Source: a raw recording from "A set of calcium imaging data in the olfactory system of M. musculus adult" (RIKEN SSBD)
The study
The authors use in vivo two-photon GCaMP imaging in adult mice to compare activity during nasal airflow and during odors at several dilutions, in sensory neurons, their axon terminals, and mitral/tufted (M/T) cells of the olfactory bulb.

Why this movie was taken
It is one trial of a concentration series with odor mixtures and blanks. The mouse is tracheotomized and artificially sniffed, one cycle per 0.6 s (inferred). The label 'Guamix100' is read as a mixture containing guaiacol, 1:100; proportions are unknown. GCaMP3 reports calcium in M/T cells, inferred to be dendrites in glomeruli. Both panels show the same 509 x 24 µm strip. Top: fluorescence, fixed contrast, lightly smoothed. Bottom: dF/F against the mean of 48-53 s, blurred by 4 µm: black no change, red +30%, yellow +80%, white +150% or more, blue -25%, cyan -50%. The 207 frames, 0.106 s apart, each average 3 scans and cover 48.0-69.8 s of a 73 s recording. Odor onset, about 55 s, is only inferred from signal timing in sampled trials; the offset is not given. Detector offset was not subtracted, and motion and bleaching were not corrected.

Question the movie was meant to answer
Does M/T cell calcium change during this odor trial, where along the strip, in which direction, and with what timing, including any relation to the sniff cycle?

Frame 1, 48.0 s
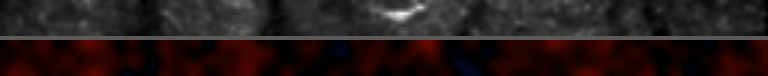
The mitral and tufted cells here are the output neurons of the olfactory bulb. Each typically sends one apical dendrite into a single glomerulus, where it branches into a tuft and receives glutamate from axons of sensory neurons sharing one odorant receptor. Periglomerular and short-axon cells shape that input, so an odor can excite some glomerular outputs and suppress others. Sensory neurons can also respond to the pressure of airflow, giving the circuit a sniff-locked rhythm before any odor arrives. GCaMP3 follows calcium entering through synaptic receptors and voltage-gated channels during firing, smoothed over hundreds of milliseconds. The trial asks how the odor mixture changes this airflow-driven activity.

At this moment, about 7 s before the inferred odor onset, the dendrites are near their resting calcium. Granular neuropil fills several domains, probably neighbouring glomeruli, separated by darker gaps that may be borders or vessels. One compact, very bright process near the middle could be a strongly labelled dendrite or cell; its brightness alone does not mean it is active. Calcium is slightly above the baseline mean across much of the strip, with a few patches slightly below. That may be one phase of the sniff cycle, but noise, movement or early bleaching could produce the same pattern in a single frame.

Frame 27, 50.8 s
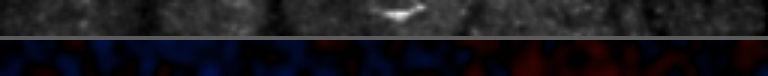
The mitral/tufted dendrites are still in their pre-odor state, but their calcium already follows the sniff. In four of the five domains it rises and falls once every 0.60 s, by only about 4-5% either side of baseline, without climbing. At 49.4 s the domains right of the bright process are near their low point, about 3-5% down, while those to its left sit near baseline; at 49.8 s the domain just left of the central gap is about 7% up. These snapshots catch one rhythm at slightly different points: the right-hand domains lead the left-hand ones by roughly 0.1 s. The central domain around the bright process hardly takes part, at under 1%.

With no odor, the likely drive is airflow pressing on mechanosensitive sensory neurons, and sniff-locked input to most glomeruli is known in mice (PMC7378796). The central dendrites probably receive little of it. Their quiet also argues against a field-wide brightness ripple or tissue movement, and the return above baseline makes bleaching alone an unlikely cause. The bright process stays steady, so it gives no sign of activity.

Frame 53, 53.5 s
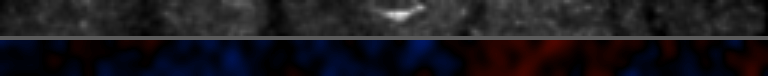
The mitral/tufted dendrites are still in their pre-odor state, with no lasting rise or fall, and the 0.60 s rhythm continues in every domain except the central one. The exception comes at 52.1 s, when the otherwise quiet domain around the bright process rises about 8% (13% or more in places), strongest between its two flanking dark gaps, and is back at baseline by 52.4 s. Its neighbours are at their ordinary sniff peak, 4-6% up, at the same moment. The bright process itself barely changes, which argues against a field-wide brightness jump.

One stronger pulse of sensory input, timed to a sniff, could lift a whole dendritic domain this way, and the gap-bounded rise supports the idea that the gaps separate glomeruli. It is not repeated on the next sniffs, so the central domain is not regularly driven by airflow. The intervening domain on its left swings just as far on most cycles, about 8% down and 6% up, and the domain on its right reaches 10% at 53.3 s. Until the odor arrives, a brief change of this size cannot count as a response.

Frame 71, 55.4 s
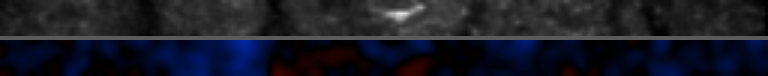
The mitral/tufted dendrites keep rising and falling with the 0.60 s sniff, and no odor response has begun. The strongest pulse comes at 53.8 s, when the domain right of the bright process rises about 15%, stopping at the gap beside it while the centre and left stay slightly low; it fades by 54.2 s. The left domains reach their own smaller peak about 0.1 s later, as on other cycles. Such a bounded pulse suggests a stronger airflow input to particular glomeruli, and pulses of up to about 20% occur in this same domain in a blank trial of the series, so it needs no odor. Most of the strip then peaks at 54.5 and 55.1 s and is low at 54.8 and 55.4 s, each pair one sniff apart. GCaMP3 usually decays slowly enough to blunt such fast swings, so the underlying firing is probably more sharply timed.

The central domain still barely follows this rhythm, at 1-2%. The intervening domain to its left ends the interval about 8% low, no deeper than at its earlier sniff troughs. Nothing around the inferred odor onset yet exceeds the airflow rhythm.

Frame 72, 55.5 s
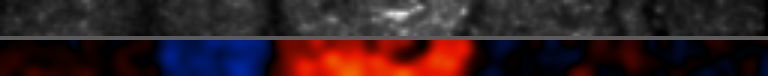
The mitral/tufted dendrites in the central domain have just received a strong, synchronous excitatory drive, probably the start of the odor response. Within about 0.1 s their calcium climbs from near baseline to about 30% above it on average, about twice the largest pulse seen earlier in any domain and nearly four times the largest in this one. The rise fills the neuropil between the two dark gaps and stops at both, as expected if sensory axons release glutamate onto tufts sharing a glomerulus. At about 130 µm wide, the domain could be one large glomerulus or two adjacent ones; its two halves rise together. These were the dendrites least moved by airflow, so the drive is new rather than a stronger version of their usual sniff rhythm.

Granules brighten in place while the neighbours stay near baseline, which makes movement or a field-wide brightness jump unlikely. The bright process changes less, about 13%, perhaps because its high resting signal masks a fractional rise. The domain just left is about 10% low, but it was already dipping at 55.4 s and had reached 9% in earlier sniff troughs, so inhibition is unproven. Persistence over further sniffs would confirm an odor response.

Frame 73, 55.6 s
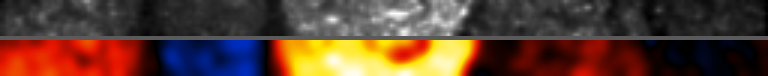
The odor response is now recruiting more than one glomerular output, and the domains are starting at different times. In the central domain, mitral/tufted calcium roughly doubles from baseline, to about 100-115% above it outside the bright process, only 0.1 s after its first jump. That suggests continuing glutamate release and burst firing, since the largest pre-odor pulse anywhere reached only about 15%. The far-left domain, near baseline one frame ago, now rises about 30% and stops at its own gap. Its sensory neurons may be less sensitive to this mixture or reached later in the sniff.

Between these two excited domains, the dendrites of the intervening one stay about 12% low. This sharp contrast rules out a field-wide brightness change. Inhibition through periglomerular or short-axon cells could hold them down, but so could weaker sensory input to that glomerulus, and the dip began before the jump. The bright process now also rises about 45%, so it probably belongs to the responding domain, unless glow from surrounding neuropil adds to it. The domain just to the right gains about 10%, within its earlier swings, and the far-right one has not moved.

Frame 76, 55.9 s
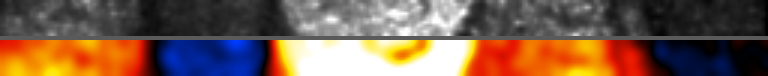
The odor response is strengthening and has spread to a third group of glomerular outputs, just right of the central domain. Mitral/tufted calcium there rises to about 25% by 55.7 s, pauses, then jumps to about 50% at 55.9 s, exceeding its largest pre-odor pulse. These dendrites lag the central ones by 0.1-0.2 s and climb more slowly, perhaps because their receptors bind the mixture more weakly or their tufts need longer to reach burst firing. The central domain slows too, then reaches 150% or more across most of its width, where the scale saturates. The far-left domain goes from about 42% through a slight dip to 54%. A pause shared by separate domains about 0.3 s after onset fits the end of one sniff's input and the start of the next; the same step appears in weaker-dose trials of this series.

The intervening domain sinks to about 15% below baseline and has now been low for about 0.5 s, skipping the upswing its sniff rhythm should have brought near 55.8 s. This is a real suppression, deeper than any pre-odor trough. Lateral inhibition is possible, but in other recordings suppressed mitral/tufted cells usually show a matching loss of glutamate input (PMC8059884). The far-right domain also misses its usual upswing, drifting to about 3% below baseline.

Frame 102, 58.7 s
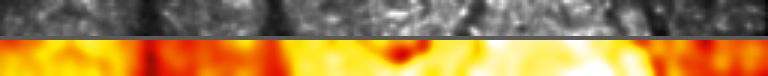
The odor response has become sustained and now involves every domain, each following its own time course with a strong sniff rhythm on top. Mitral/tufted calcium rises and falls once per 0.60 s, by about 8-20% either side of its running level, two to several times the pre-odor swing, so each sniff delivers a fresh packet of odor-driven glutamate. The central dendrites stay near or beyond the 150% ceiling until 57.3 s, then sink with each sniff to about 85-105%. Weaker-dose guaiacol trials hold this domain near the ceiling, so the early decline belongs to the strong dose; adaptation of sensory neurons or presynaptic inhibition of their terminals could explain it. The domain just to the right catches up by 56.3 s, peaks near 150% at 56.8 s and eases to about 130%; its sag at 57.7 s is a sniff trough. The far-left domain peaks near 110% and swings between about 60 and 100%.

The intervening domain reverses: its dip is gone by 56.3 s, and successive sniff peaks climb through 17, 29 and 40% to 48% at 58.7 s. Such build-up fits slow recruitment of a less sensitive glomerulus, which higher concentrations can produce at the level of glutamate input (PMC8059884). In the two weaker guaiacol trials it stays suppressed throughout, so strong odor has overcome the early suppression. Scattered glow is unlikely, because the central domain is dimming. The far-right domain rises last, to about 50% by 57.0 s, and peaks 0.1-0.2 s after its neighbour on each sniff.

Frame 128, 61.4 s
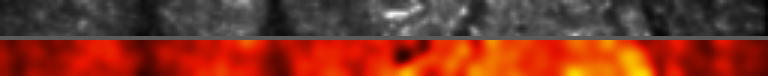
The odor response is adapting unevenly, and only at the end of this stretch does it start to shut down. Central and far-left mitral/tufted calcium keeps sinking sniff by sniff, as it has for over a second: successive central peaks are about 83, 70, 49 and 38%, far-left ones 69, 59, 46 and 37%. The domain right of centre also declines, from peaks of about 116% to 75% at 61.0 s, more slowly at its right edge, which still peaks near 100%. Weakening sensory input under a strong odor, or growing presynaptic inhibition, could do this; high concentrations make glutamate input to the most sensitive glomeruli adapt strongly (PMC8059884).

The intervening domain does not adapt. Its peaks hold at 54-60% on each sniff, with troughs near 25-30%, so it becomes one of the stronger responders as its neighbours fade, and scattered light cannot explain it.

From about 61.1 s the change is abrupt: by 61.4 s the intervening domain has dropped from about 60 to 30% and the right-hand one from 75 to 40%. The odor was probably withdrawn near 61 s, since other odor trials of this series collapse at about this time whatever the dose. The central dendrites, already near 30%, do not join this fall, and no domain is fully back to baseline.

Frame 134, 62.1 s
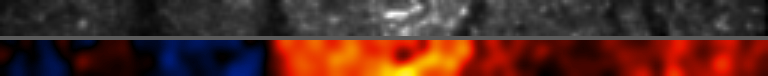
The odor drive is collapsing in three domains while the central one turns upward, so neighbouring glomerular outputs now move in opposite directions. The far-left dendrites fall from about 25% to baseline and the intervening ones from about 30% to 6% below it, and the domain just right of centre drops from about 40% to 10%. This common timing fits withdrawal of the odor near 61 s. Central mitral/tufted calcium instead makes a small sniff-sized bump to about 40% at 61.7 s, dips to 30%, then climbs to about 45-50% by 62.1 s, bounded by the same two gaps as at onset. The far-right domain keeps its sniff rhythm, peaking near 38% at 61.9 s and easing to 22%.

Granules stay in place, so movement or a field-wide brightness change is unlikely. The central rise needs renewed drive just as odor seems to leave. Sensory neurons that had been desensitized or silenced by the strong dose may be recovering while some odorant lingers, or inhibition of their terminals may be lifting. The intervening domain again falls as the centre rises, as at onset, which fits lateral inhibition, but loss of its own odor drive is at least as likely because the far-left and right domains fall with it.

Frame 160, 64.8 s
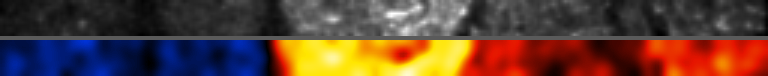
The central mitral/tufted dendrites have entered a second, sustained phase of excitation, so their low near 61 s was a trough rather than the end of their response. Their calcium climbs one sniff at a time, with peaks of about 62, 97, 96 and 105% between 62.3 and 64.0 s and troughs rising from 48 to about 74%, still below the first peak. This domain hardly followed airflow before the odor, yet each sniff now moves it by about 18% either side of its mean. Fresh drive therefore arrives with the airflow, probably odorant still in the nose or on sensory neurons left sensitized, while release of their terminals from inhibition could amplify it. Weaker guaiacol trials show no such second phase: there the centre falls steadily once the odor ends. Excitation appearing after odor offset is also known from other mouse bulbs (PMC13066794).

The intervening dendrites stay about 10-19% below baseline, with a reduced rhythm, and the far-left ones settle near 10% below with their rhythm gone, so both have probably lost sensory drive, with or without lateral inhibition. In a blank trial the far-left domain shows no such drift, which argues against bleaching. The domain just right of centre reaches baseline by 62.6 s, sits there until about 63.3 s, then recovers to about 18% while the centre stays high, so inhibition is not simply proportional to central activity. The far-right domain swings between about 18 and 37%, nearly opposite to the centre.

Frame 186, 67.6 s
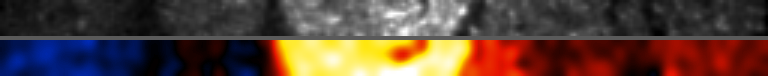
The central mitral/tufted dendrites hold their second plateau, with every sniff clearly marked on it. Their calcium swings between about 75% and 105% above baseline once per 0.60 s, without declining. The far-right domain does the opposite on each cycle, between about 17 and 36%, and the domain just right of centre now swings with it. This opposition argues against common brightness changes or movement and shows that neighbouring glomeruli are driven at different sniff phases. Part of it is new: both right-hand domains now peak about 0.2 s later in the sniff than before the odor, a shift absent from a blank trial, while the intervening domain has kept its old phase. The odor has therefore left a lasting change in sniff timing, perhaps because lingering odorant activates these sensory neurons later than airflow alone does.

The intervening dendrites recover gradually: their sniff peaks rise from about 5% below baseline to just above it, and their troughs from 14% to about 7-9% below. Because the centre stays excited, inhibition simply tracking its activity looks less likely; inhibition may be fading, or the dendrites' own airflow drive returning with their rhythm. The far-left domain remains flat, about 10% low, with no sniff rhythm at all, so suppression lifts glomerulus by glomerulus.

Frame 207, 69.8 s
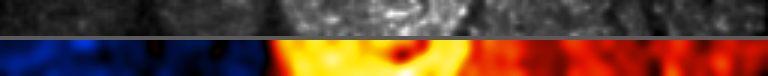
The mitral/tufted dendrites end this stretch still excited, about 14 s after the response began and more than 8 s after the odor probably ended, with a sniff rhythm riding on a steady level. In both domains right of centre, calcium peaks on every sniff at about 30-35% and dips to about 16-20%. The central domain does the reverse, about 75% against 100-105%, while its edges stay fixed. The opposition has held cycle after cycle, so it is a stable phase difference between glomeruli rather than a chance pattern, and the fixed granules make movement an unlikely cause. Its drive may be odorant still clinging in the nose or a lasting change in how these sensory neurons respond to airflow; the calcium alone cannot separate them.

The intervening dendrites now swing between about 8% below and 4-7% above baseline, close to their pre-odor size, so their own rhythm and level have largely returned. The far-left ones stay about 10% low and show no sniff rhythm, which points to lost sensory drive; lasting inhibition is also possible, but a blank trial shows no comparable drift, so bleaching is a poor explanation. Overall, the trial leaves neighbouring outputs in different states: sustained excitation, lingering silence and near recovery.

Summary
Mitral/tufted dendrites in each glomerulus receive glutamate from sensory axons sharing one receptor, while local interneurons shape that input. From 48.0 to 55.4 s, calcium in four of five domains rose and fell about 4-5% with every 0.60 s sniff; the central domain barely did. At 55.5 s the centre jumped about 30%, and most of it reached 150% or more by 55.9 s. The far-left domain followed at 55.6 s, the one right of centre at 55.6-55.9 s and the far-right one after 56.1 s, while the intervening domain fell about 15% below baseline before climbing sniff by sniff. Centre and far left then declined from about 57.3 s, whereas the intervening domain held peaks of 54-60% from 59.2 to 61.0 s. Around 61.1-62.0 s all but the central and far-right domains collapsed together, probably at odor withdrawal. The centre, which had sunk to about 30%, rose again to swing between about 75 and 105% until 69.8 s. The intervening domain largely recovered; the far-left one stayed about 10% low and lost its sniff rhythm.

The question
The movie answers this well, apart from cause. Mitral/tufted calcium clearly changes: 55.4 against 55.9 s shows strong excitation in the centre, weaker excitation to its immediate right and far left, and an early decrease between centre and far left. A blank trial shows only sniff-sized swings, up to about 20%, and three other odor trials start at 55.3-55.5 s and collapse soon after 61 s, so the change can be assigned to odor lasting roughly 6 s, although stimulus times were not recorded. Onset order is resolved to about 0.1 s. A 0.60 s rhythm, matching the inferred sniff, is present before, during and after the odor. During odor it grows to about 7-20% either side of the running level. Afterwards the two right-hand domains peak about 0.2 s later in the cycle than before, and opposite to the centre; the blank shows no such shift. Sniff pressure itself was not recorded, the scale saturates at 150%, and this is a single trial at this dose.

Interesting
First, the central domain responds twice. It fades during the odor and recovers after it, while weaker guaiacol trials show steady excitation and then simple decay. Strong-dose desensitization or silencing of sensory neurons, followed by recovery while odorant lingers, could explain this; so could release from presynaptic inhibition. I am confident of the two phases and their absence in the two weaker guaiacol trials seen, not of the cause. Vary odor duration with photoionization-detector timing, and image sensory terminals while blocking GABA-B receptors.

Second, the intervening domain goes down, up, then down, and recovers while the centre stays high. At the two weaker guaiacol doses it is only suppressed during odor. High concentrations can recruit slow glutamate input to weakly responsive glomeruli, and suppressed mitral/tufted cells usually show reduced glutamate input (PMC8059884), so lateral inhibition is only one candidate. Image glutamate on these dendrites, silence periglomerular or short-axon cells, and test mixture components separately.

Third, the odor leaves a lasting change in sniff timing: the right-hand domains shift later, the centre gains a rhythm it lacked, and the far left loses its own. My confidence in the pattern is high, in its cause low; lingering odorant or altered airflow sensitivity are both possible. Flush the nose with clean air, change the sniff rate, and align each frame to recorded nasal pressure.

